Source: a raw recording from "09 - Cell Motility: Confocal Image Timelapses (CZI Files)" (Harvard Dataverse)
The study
Live cells carrying a constitutive red reporter were imaged hourly in hydrogels (3D culture inferred) in three conditions: Control, Stiff and CondMed, inferred to mean untreated, gel stiffening and conditioned medium. Each has three gels and three fields per gel, filmed in four sessions. Species, cell type and gel composition are not stated.

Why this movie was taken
It is one of many recordings made to track cell motility; this one is CondMed, gel 3, field 3. Left (grey): the red reporter, maximum projection of 27 planes, nominal step 5.67 µm. Right: the same signal in red over brightfield (grey, middle plane only), used by the authors to track gel drift. Both show one 639 µm field, 1.07 µm/pixel, 10x/0.30. Nine frames, 1 h apart, labelled hours 37-45 (file clocks suggest about 2 h later); hour 0 and treatment timing and dose are unknown. Drift is uncorrected: motion shared by the whole field is gel or stage drift. Cells can brighten or fade by crossing the imaged depth, and lack of red does not mean lack of reporter. The brightest parts saturate. Large round brightfield outlines are unidentified.

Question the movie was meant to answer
Do individual cells move or change shape relative to the gel over these 8 h, and if so how?

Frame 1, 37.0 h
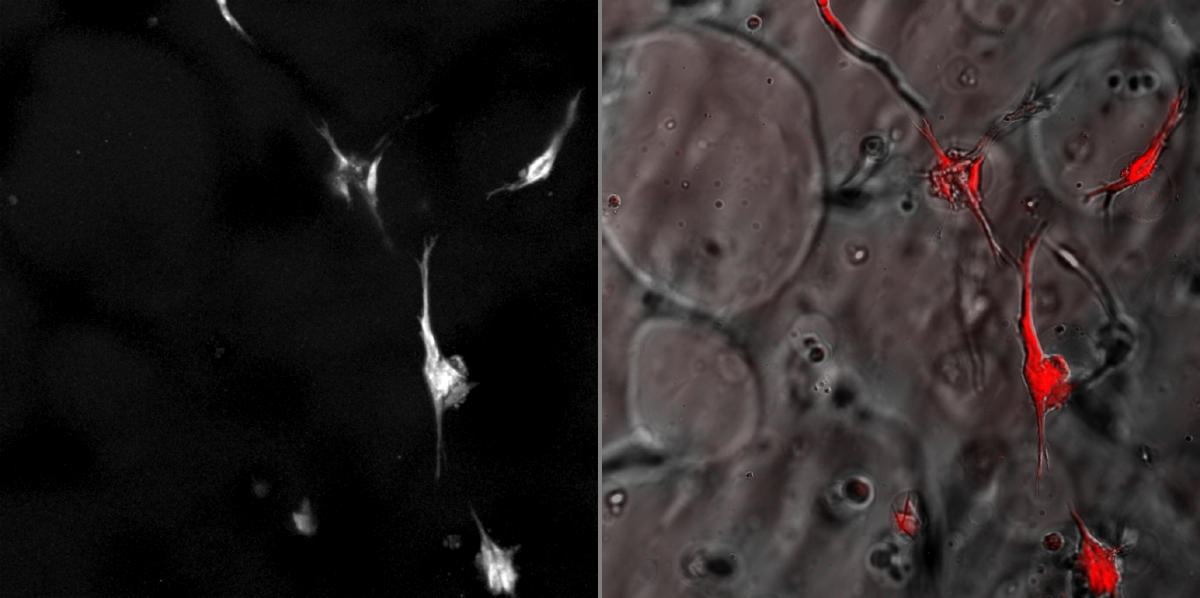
The cells here have spread inside a hydrogel, probably in the protrusive, mesenchymal-like way fibroblasts do in other 3D matrices. Such cells usually push out processes by actin polymerization, grip the matrix through integrins and pull with myosin, and in tight gels they often have to cut a path with proteases. The constitutive reporter fills the cells and shows their shape, not their signalling or adhesion. Conditioned medium, inferred here, would add secreted factors that could alter protrusion or contractility, but this field alone cannot show that effect.

By 37 h the cells are already polarized. The central cell, if it is a single cell, spans roughly 250 µm: a long process forks at its tip, a thin one extends the opposite way, and lobed, ruffle-like protrusions leave one flank of the body. Above it, a branched cell or small cluster sends a process toward that forked tip, though a projection cannot prove contact. A neighbouring bipolar cell lies within a large round outline in projection, perhaps at a different depth. Brightfield also reveals elongated processes with little or no reporter, and small rounded bodies, perhaps unspread or dying cells.

One frame shows shape, not motion; the next hours will test whether these processes extend, retract or carry their cell bodies along.

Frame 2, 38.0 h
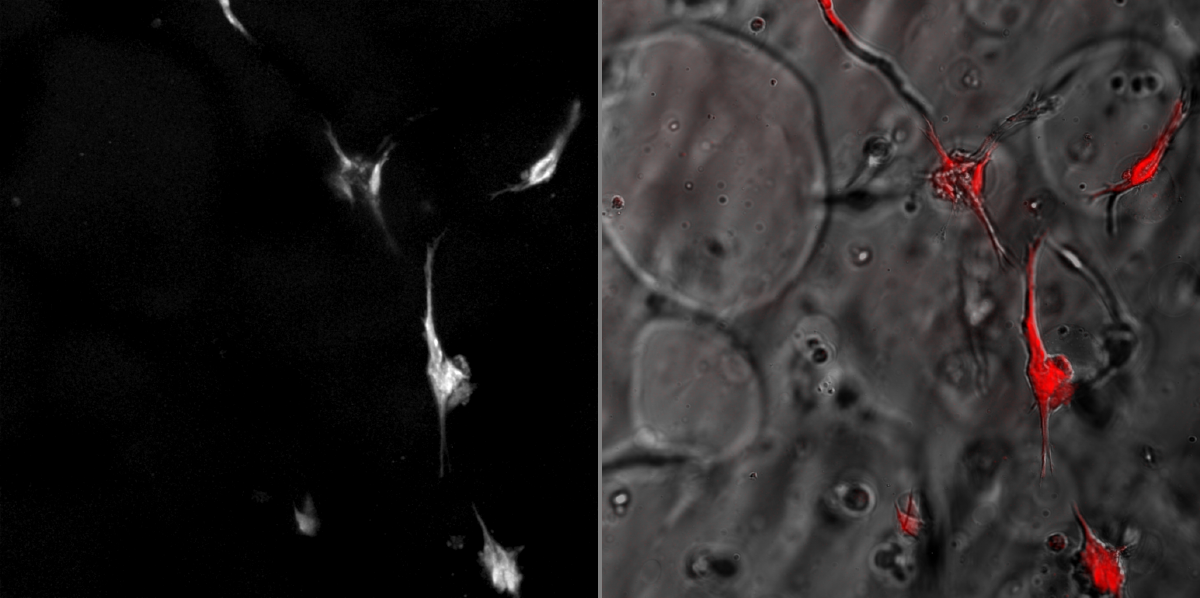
The central cell is remodelling its leading process without moving its body. The side prong that pointed toward the branched cell has shortened or folded in, while reporter in the tip reaches about 10 µm farther, beyond the roughly 4 µm of drift the whole field shares. At 37 h brightfield already showed a fine filament running about 20 µm ahead of the reporter along this heading, so cytoplasm may be filling an existing process rather than new actin assembly lengthening it. All the bright cells also dim this hour, which could exaggerate the prong's loss.

The cell body, trailing process and flank lobes keep their places relative to the gel, so the lobes are lasting structures rather than brief ruffles, although hourly frames would miss faster cycling. The bipolar cell barely changes.

Reporter-negative brightfield structures are livelier. Between the branched cell and the large outline, a dark, out-of-focus spindle, probably a cell, now sends a faint process across the outline's rim while a trailing one points back toward the branched cell. Beneath the smaller outline, an elongated structure reaches about 25-30 µm farther, perhaps another extending process, though focus could contribute.

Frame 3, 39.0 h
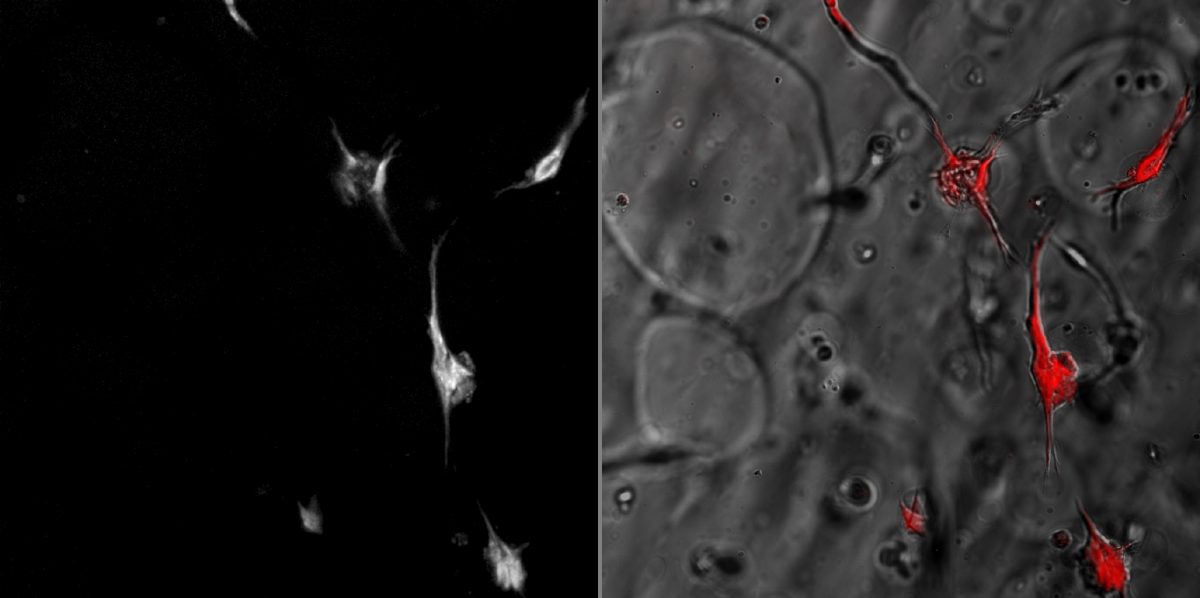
A reporter-negative cell appears to be setting out to migrate while the red cells stay put. The dark spindle beside the large outline now has a process reaching about 35 µm inside the rim, its trailing process is no longer visible, and its body has rounded at the rear and edged about 10 µm toward the rim, well beyond any residual drift. A front that grips while the rear lets go would give this shape; the body is out of focus, so its depth relative to the outline is unknown.

The whole field drifts about 5 µm right and 2-3 µm up. Beyond that, reporter in the central cell's tip has gained roughly another 10 µm, along the filament brightfield already showed at 37 h, so cytoplasm entering an existing thin process fits at least as well as new actin-driven growth. The lost prong is little more than a bump. The body has not followed: it and its flank lobes move only with the gel. A small point on the lower lobe has drawn back about 5 µm, so the lobes last while their edges turn over.

The branched cell's upper arm has lost reporter signal but remains in brightfield; reporter is fading in all the bright cells, so weaker detection fits better than retraction.

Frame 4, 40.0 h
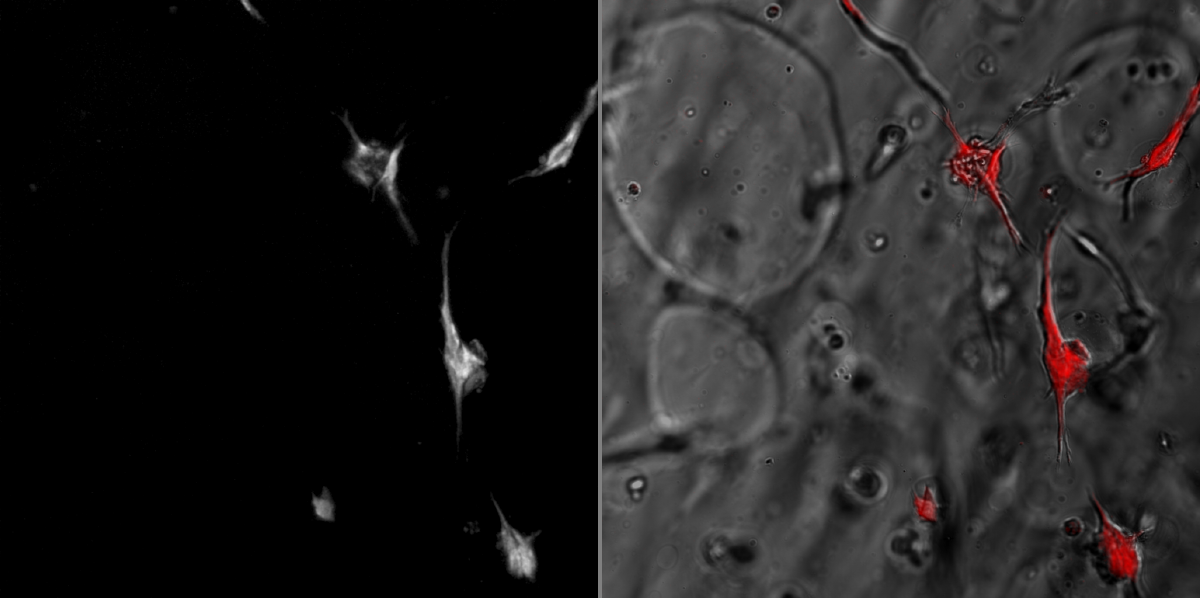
The reporter-negative cell beside the large outline has moved its body across the rim. Allowing for a gel shift of about 12 µm right and 12 µm up, roughly three times last hour's drift, its centroid advances about 35-40 µm in the hour; most of the cell now lies bent inside the outline in projection, with a tail back across the rim, while nearby particles keep their places. Process first, body next and rear last is how dermal fibroblasts move in protease-degradable synthetic gels (PMC3857815), so this is probably mesenchymal migration, though whether it enters the round structure or passes above or below it is unknown.

The central cell's reporter now stops about 15-20 µm short of its 39 h reach, with a faint trace beyond. The brightfield filament is unchanged there and every bright red cell is dimmer, so fading of a thin, weakly filled process is more likely than withdrawal. Body, flank lobes and trailing process move only with the gel.

The branched cell or cluster shows a thin spike of about 20 µm beside the base of its lower process and a fainter, shorter one on the opposite side, perhaps new actin-rich probes. Its body looks sharper, so a depth shift could have helped reveal them.

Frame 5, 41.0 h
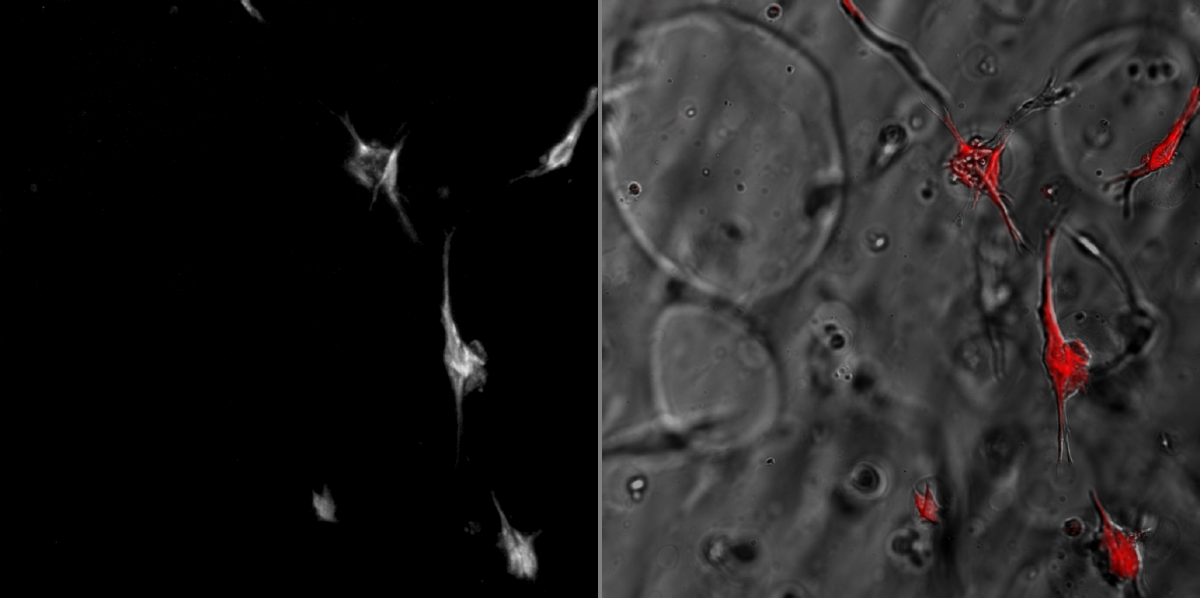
The red cells keep probing from fixed bodies. The gel barely drifts (about 1 µm). The branched cell or cluster holds spikes on both sides of its lower process: the first has lengthened by about 10 µm and its opposite, seen in brightfield too, is plainer, so these are not one-frame flickers. Actin-bundled, filopodium-like probes would look like this, although actin is not labelled.

The central cell's reporter-filled tip stops about 10 µm short of its 40 h position. Brightfield still shows the fine filament running on unchanged, and reporter is near its dimmest in all the bright cells, so the process has probably lost visible signal rather than drawn back. Body, flank lobes and trailing process hold station. The small isolated cell has a more jagged upper edge, perhaps from short protrusions.

The reporter-negative cell that crossed the large rim stays just inside it, with its tail across the rim thinner, as if the rear were letting go. At the lower edge of the smaller outline, an elongated structure's visible end now reaches roughly 30-40 µm farther across that outline. It could be a cell process extending along an interface, but it was faintly hinted at before, so a focus shift in single-plane brightfield is equally plausible.

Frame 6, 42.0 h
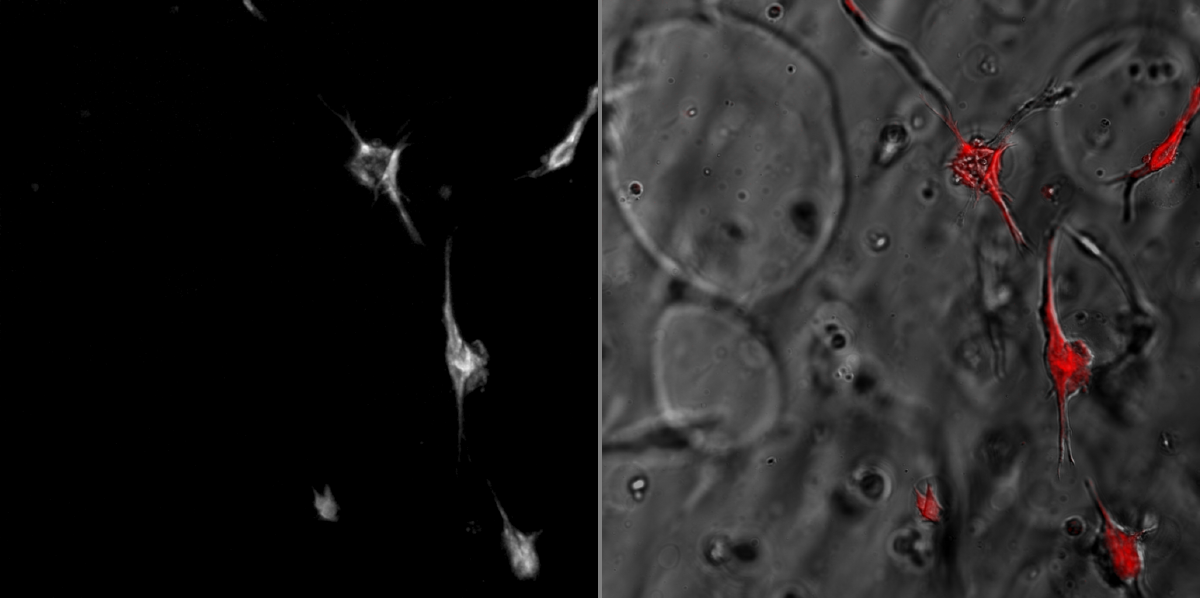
The reporter-negative cell at the large outline completes its crossing. Its tail leaves the rim, the body becomes rounder, and it shifts about 25-30 µm farther inward while nearby particles stay put. Release of the rear and contraction of the body would do this, and it now lies about 75 µm from where it stood at 38 h.

The red cells' bodies stay in place, with gel drift of only about 1 µm, as their processes change. The lower cell sends its thin process about 13 µm toward the central cell's trailing end; reporter and brightfield agree, so this is real extension, probably actin-driven. Reporter becomes continuous along the branched cell's upper-left arm, following a filament that brightfield already showed an hour ago, so most of that change is filling or detection rather than growth. The bipolar cell's shorter left-hand prong loses its hooked end, about 5 µm. The central cell's reporter-filled tip recedes again, but its brightfield filament persists and reporter is at its faintest, so withdrawal is not shown.

The structure at the smaller outline shortens and fades, so its apparent 41 h advance was not sustained.

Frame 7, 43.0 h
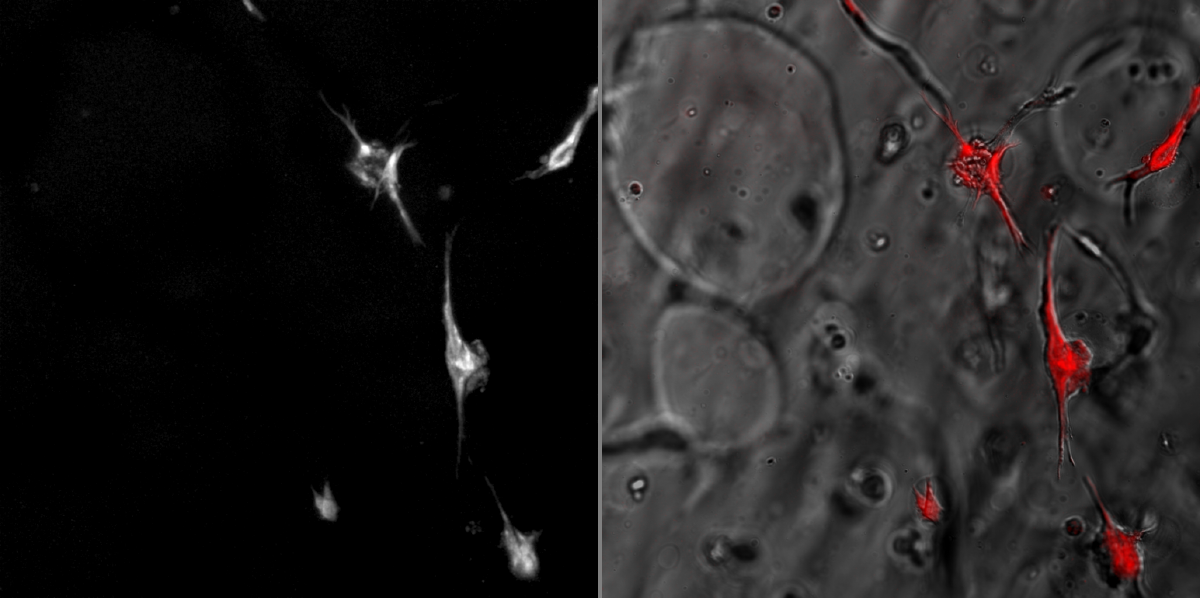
The red cells stay anchored while their fine processes turn over, in a gel that barely drifts. Reporter brightens in every red cell this hour, so its farther reach along several thin processes is mostly better detection. The central cell shows why: reporter reaches roughly 10 µm farther into its leading tip, yet the fine brightfield filament beyond has shortened by about 10-15 µm. That is the clearest sign so far that the filament itself has lost grip or left the plane.

The branched cell's second spike, present on the far side of its lower process for the past two to three hours, has shrunk to a stub in reporter and brightfield, while the first spike remains. Its upper-right arm was already present in brightfield, so there reporter is reappearing, not marking new growth.

The lower cell's process gains a few micrometres more and now ends about 15 µm from the nearer prong of the central cell's trailing fork. No filament bridges the gap, so contact is not shown.

Beneath the smaller outline, the reporter-negative structure shortens again and thickens into a hump, as a retracting process would, although focus could contribute. The dark cell inside the large outline shifts only a few micrometres, so its inward run has ended.

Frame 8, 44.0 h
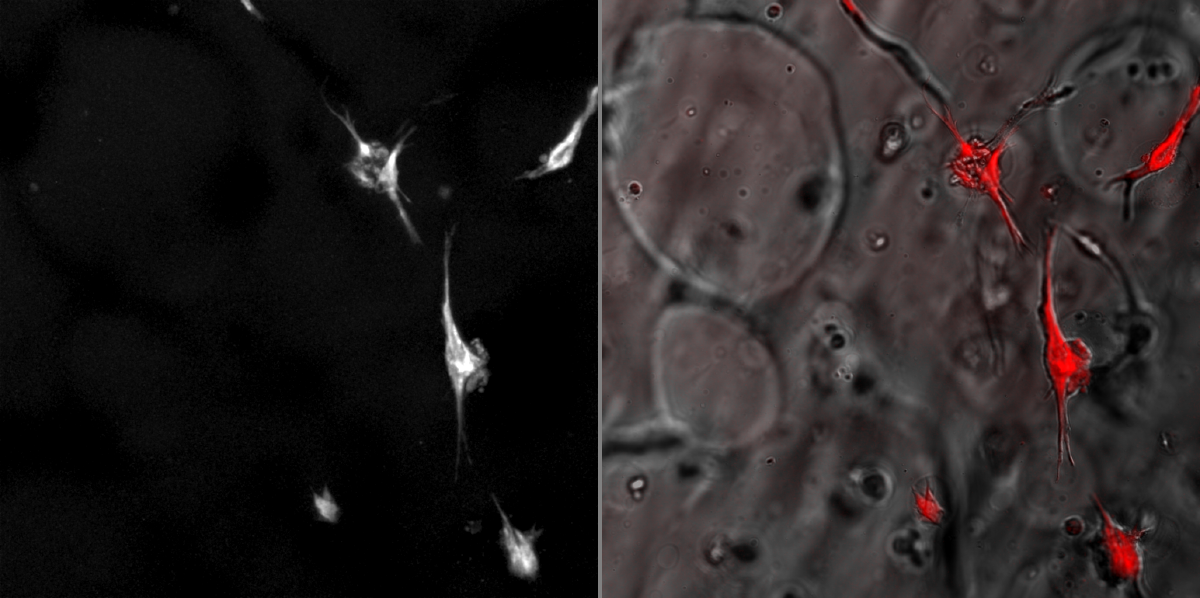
The branched cell or cluster is cycling its probes while staying anchored. The spike beside its lower process, present since 40 h, has gone, and the opposite spike, a stub last hour, is back at about 20 µm in nearly the same place it held at 41-42 h. Reporter is brighter now, which should make faint filaments easier to see, so the loss probably reflects real withdrawal or a swing. The upper-right prong has also straightened outward by roughly 20 µm, leaving a thin side branch where its bent tip lay. Local actin turnover and renewed adhesion at old sites would explain this.

The lower cell's process has drawn back about 20 µm in reporter and brightfield, widening its gap to the central cell's trailing fork to about 35 µm. The central cell's body and lobes hold station, and its reporter tip hardly changes, but in brightfield the fine end now bends aside and falls short of its earlier reach. The bipolar cell is steady.

Among the reporter-negative structures, the dark cell inside the large outline moves about 18 µm back toward the rim, so its course has reversed. Beneath the smaller outline, the structure thins, and a separate dark body has appeared just below it.

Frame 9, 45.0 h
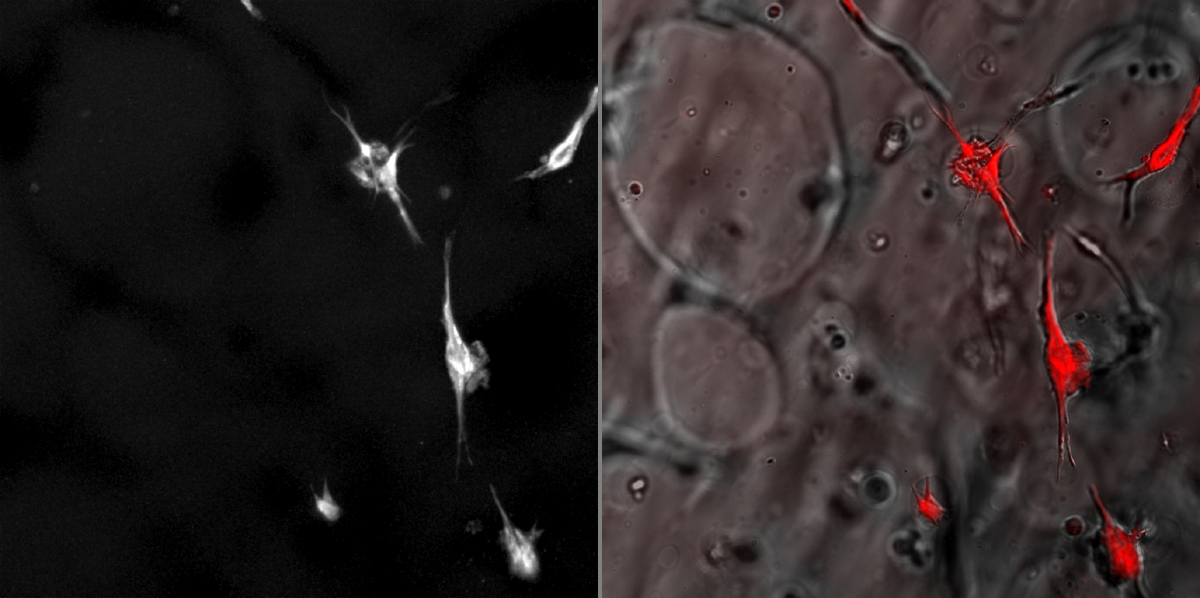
The red cells end the movie as they began it: anchored, with bodies nearly fixed in a gel that barely drifts, while their fine processes turn over. The central cell's leading tip draws back about 8-10 µm in reporter, and brightfield agrees; reporter is slightly brighter overall, so poorer detection is an unlikely cause. Its trailing fork holds and only the edges of its flank lobes change. The lower cell's process regains about 10 µm toward that fork, and the small isolated cell raises a spike by a similar amount. Local actin assembly and adhesion turnover probably drive both.

The branched cell or cluster keeps the spike it regained at 44 h while short probes reappear on the other side, so it is probing on both flanks.

The reporter-negative cell in the large outline stays near the rim and stretches back toward it. Beneath the smaller outline, the other such structure has swung off the outline, its line now leading toward the dark body below.

Over these eight hours the red cells change shape through reversible protrusion without clear migration, ending within about 4 µm of their places in the gel, while one reporter-negative cell travelled roughly 75 µm. Whether conditioned medium affects either needs the controls.

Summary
The red cells, probably mesenchymal, sit anchored in the gel and probe it with thin processes, while one reporter-negative cell migrates. In comparable 3D cultures, actin assembly extends processes, integrin grips hold them and myosin pulls on them; none of these was labelled here. The migrating cell, beside the large outline, sent a process across its rim at 38-39 h, lost its trailing process at 39 h, brought its body across at 40 h, released its tail at 42 h and moved back toward the rim at 44 h. Its net run was about 75 µm from 38 to 42 h, in the order described for dermal fibroblasts in protease-degradable gels: front, body, then rear (PMC3857815). The central cell lost one leading prong by 38 h. Reporter then advanced along a fine filament already visible in brightfield at 37 h, and faded from it over 40-42 h as all the bright red cells dimmed; the filament itself shortened only from 43 h. The trailing process and flank lobes persisted. The branched cell or cluster had spikes on both sides of its lower process from 40 h, lost one at 43 h and the other at 44 h, regained the first at 44 h and had both sides active at 45 h. The lower cell's process extended at 42-43 h, withdrew at 44 h and partly regrew at 45 h. Gel drift totalled about 23 µm right and 14 µm up.

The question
The movie answers it. The red cells change shape but do not clearly migrate: between 37 and 45 h their bodies end within about 1-4 µm of where drift alone would put them, close to measurement error or local gel distortion. The reporter-negative cell does move relative to the gel, fastest between 39 and 40 h (35-40 µm), so tracking red signal alone would miss it. Frames 38-42 h best show its crossing, and 40-45 h show side probes turning over. Reporter dims toward 42 h and recovers by 45 h, as it also does in another conditioned-medium field and a Control field, so thin-process lengths need brightfield support. Movement in depth is hidden, hourly sampling misses fast cycles and few cells are present. Any conditioned-medium effect needs quantitative comparison with the Control fields.

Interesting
1. The migrating reporter-negative cell crosses the rim of a round structure, then turns back. It may enter it, or travel over or under its surface. Confidence is high that it moves, moderate that it is a cell, low on its path in depth. Brightfield z-stacks and a second whole-cell label would tell.

2. The lower cell's process and the central cell's trailing fork point toward each other; their gap narrows to about 15 µm at 43 h, widens to about 35 µm at 44 h and narrows again, without visible contact. This could be contact sensing, a shared matrix track or chance. Confidence in a link is low. Faster imaging with matrix-fibre or bead imaging would help.

3. A long, reporter-poor strand joins the branched cell to a reporter-bright process at the upper edge, in brightfield, throughout. It may be one long cell or two in contact. Confidence is high that it persists, low on its identity. Membrane labelling and photobleaching could test continuity.

4. The central cell keeps lobes on one flank for eight hours while its thin tip turns over. They may be stable adhesive protrusions, blebs or a second overlapping cell. Confidence is moderate that they persist, low on their nature. Actin, adhesion and nuclear labels could distinguish these.

